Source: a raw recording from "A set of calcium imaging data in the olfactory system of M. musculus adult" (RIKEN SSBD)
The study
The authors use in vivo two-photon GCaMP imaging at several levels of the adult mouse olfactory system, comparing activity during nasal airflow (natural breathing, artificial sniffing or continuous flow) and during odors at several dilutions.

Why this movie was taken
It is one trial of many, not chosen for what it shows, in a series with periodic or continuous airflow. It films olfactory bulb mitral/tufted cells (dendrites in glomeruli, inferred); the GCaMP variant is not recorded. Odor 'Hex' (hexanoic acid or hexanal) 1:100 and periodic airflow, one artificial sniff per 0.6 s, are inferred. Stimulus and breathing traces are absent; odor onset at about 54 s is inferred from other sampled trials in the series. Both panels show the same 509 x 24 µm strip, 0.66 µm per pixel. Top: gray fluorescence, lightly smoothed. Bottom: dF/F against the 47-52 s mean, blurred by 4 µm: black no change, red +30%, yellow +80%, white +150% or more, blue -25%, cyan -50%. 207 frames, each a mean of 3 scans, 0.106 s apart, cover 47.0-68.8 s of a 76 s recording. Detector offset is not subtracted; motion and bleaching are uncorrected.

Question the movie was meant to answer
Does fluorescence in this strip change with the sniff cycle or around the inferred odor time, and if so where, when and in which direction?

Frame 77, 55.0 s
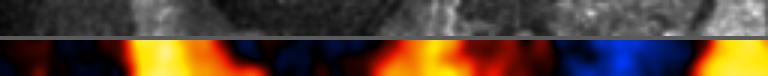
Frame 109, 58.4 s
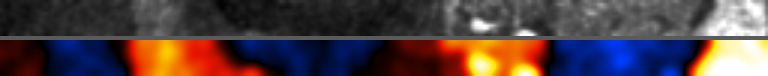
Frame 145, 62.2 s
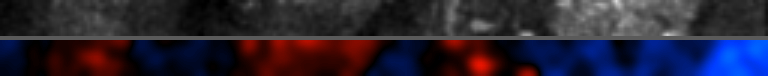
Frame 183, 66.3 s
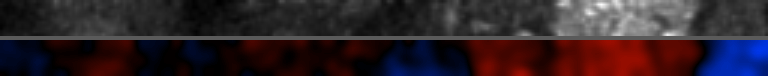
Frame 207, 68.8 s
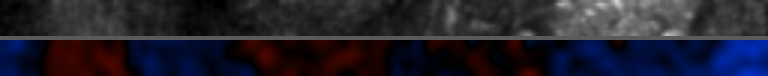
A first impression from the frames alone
Deep, seconds-long depression follows an odor response whose peaks barely faded. Seen: the neighbour peaks near 150% at 54.7 s and still near 140% at 58.4 s, so the pulse peaks show little adaptation. The levels between pulses sink from about 85% at 55.7 s toward about 50% by 57.6-60.0 s. From 60.9 s it drops 25-28% below its mean, almost loses its airflow cycle, and is still about 12-23% below at 68.8 s. My notes report the same depression in three other trials. Inference: if fatigued receptors alone caused it, the peaks should have faded too. A slow negative process that builds during the odor fits better: GABA-B feedback on sensory terminals, a calcium-activated potassium current, or a loss of tonic drive that strong odor can overcome. Adaptation selective for the weak airflow drive remains possible.

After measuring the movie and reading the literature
Odor-activated glomerulus goes quiet for seconds afterwards
In four of four trials, one glomerulus in the mouse smell centre that was strongly excited by about six seconds of odor then dropped below its resting brightness for at least eight seconds, and in both trials with pulsed airflow it stopped following the airflow while the glomerulus next to it kept following it.

Two parts of the first reader's argument fail. The colour panel is clipped; in pixels that never saturate, odor-pulse peaks fall 13-20%, and in four of four movies the absolute fall equals or exceeds the later depression. That is the reader's own refutation condition, although part of the fall is an early decline, and from the third pulse on it is smaller than the depression. The levels between pulses are almost flat, so there is no sign of a process building up through the odor.

The after-effect itself is real. In four of four movies the odor-excited glomerulus at the right end drops to 18-26% below its raw mean and is still 11-18% below after 67 s. In two of two movies with pulsed airflow it also nearly stops following the airflow, with the rhythm falling close to the noise floor (0.038 to 0.0065, floor 0.0047; about 0.021 to 0.0042, floor 0.0034), while the adjacent bright glomerulus keeps its rhythm in the same frames (0.118 to 0.115; about 0.076 to 0.067). Lost airflow or a global change cannot explain this, and focus shift or bleaching is unlikely: the rhythm fell about 80%, more than the mean, and the signal partly recovers. Frame averaging and the excerpt cannot create it either, though full recovery lies outside the clip.

How general it is remains limited. A second odor-responsive glomerulus lost more than half of its airflow rhythm in the same two movies. But the depth of depression does not follow odor response across the strip (Spearman -0.24 to 0.02), many unresponsive regions dip slightly under continuous airflow (12 of 18 and 13 of 18 bins), and the odor-responsive cell-like bodies stay above baseline. The clear tonic depression is therefore a finding about one glomerulus.

Cause and mechanism are untested. I favour adaptation of the stimulated channel, most simply in its receptor neurons (about 50%): weak airflow and tonic drive are lost while strong odor still works, habituation after longer odor has been traced to the periphery (PMC4585128), and airflow responses share the odor transduction cascade (established knowledge). A process inside the bulb is a serious rival (about 30%), since bulb output can adapt more than its input (PMC8474650).

Suppression of odor-activated mouse glomeruli after odor is already published (PMC13066794). What I did not find is the loss of airflow following in one glomerulus beside an intact one. The likely source paper, Iwata and colleagues 2017, could not be read, and all trials come from one strip, odor and dilution.

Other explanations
1. Slow negative process in the bulb (GABA-B on terminals, potassium current, intraglomerular inhibition), about 30%. For: slow, local; a subtractive process also fits similar absolute falls of peak and baseline; bulb-made adaptation is published. Against: the two features the reader offered for it, non-fading peaks and steadily sinking troughs, fail. Nothing here separates it from receptor adaptation.
2. Lateral or feedback inhibition aimed at this glomerulus, about 13%. For: after-odor suppression of odor-activated mouse glomeruli is known; the depression does not scale with response size over the strip. Against: the bright glomerulus, suppressed during odor, regains its cycle at once.
3. Focus shift, drift or bleaching, about 3%: shifts 0.05 px or less of the reduced grid after odor; partial recovery. Neighbour texture correlation drops to 0.74-0.94 from 0.97-0.99, so a small contribution is not excluded. Uniform dimming would cut the cycle about as much as the mean (47%), but it fell about 80%.
4. Lost airflow, global state change or scattered light, about 4% together: the bright glomerulus cycle is kept, and the neighbour's is lost while the bright one's is present. Small widespread dips under continuous airflow may be a weak global component.

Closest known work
NEAREST: PMC13066794 (opened, passages): mouse mitral/tufted glomerular dendrites, 5-s odors. Same: odor-activated glomeruli are suppressed after odor offset, for seconds or longer. Differs: slower population analysis; loss of airflow-locked signal not seen in passages read. That loss, in one glomerulus beside an intact one, is all that is left as new.
PMC4585128 (opened, passages): glomerular habituation after 30-s odor attributed to reduced peripheral input. Differs: tests later odor responses, not plain airflow.
PMC8474650 (opened, passages): input and output imaged; output adapts more; a few output glomeruli change polarity or are suppressed. Differs: repeated odor pulses, no airflow cycle.
PMC3610170 (opened, passages): habituating sniff-by-sniff M/T glomerular responses; no undershoot in passages read.
PMC6397952 (opened, passages): M/T concentration-change responses, adaptation proposed.
PMC13116878 (opened, passages): basal glomerular activity partly airflow-driven; no seconds-long after-effect in passages read.
PMC7378796 (opened, passages): sniff-locking in OSNs and M/T cells; no after-odor loss in passages read.

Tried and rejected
Reading peaks from the dF/F panel: rejected, clipped at +150%; replaced by never-saturating gray pixels with gamma undone; a stricter max <0.9 set gives the same answer. Dropping saturated pixels selects dimmer ones.
Exact offset subtraction: the gray display floor need not equal the detector offset, so floor-removed percentages are approximate; peak-against-undershoot comparisons are absolute.
Excerpting and averaging: 3-scan averaging (0.106 s, under 6 frames per 0.6-s cycle) blunts and jitters single peaks and troughs; it cannot make an 8-s drop or remove the cycle in one glomerulus only. The movie ends at 68.8 s, so full recovery is unseen. Spatial blur could carry signal across the edge, not produce an opposite change.
Claim that depression follows odor response over the strip: tested and not supported; narrowed to the neighbour.
Dose or duration dependence: not testable. Registration during odor gave spurious shifts; only pre/post windows used.

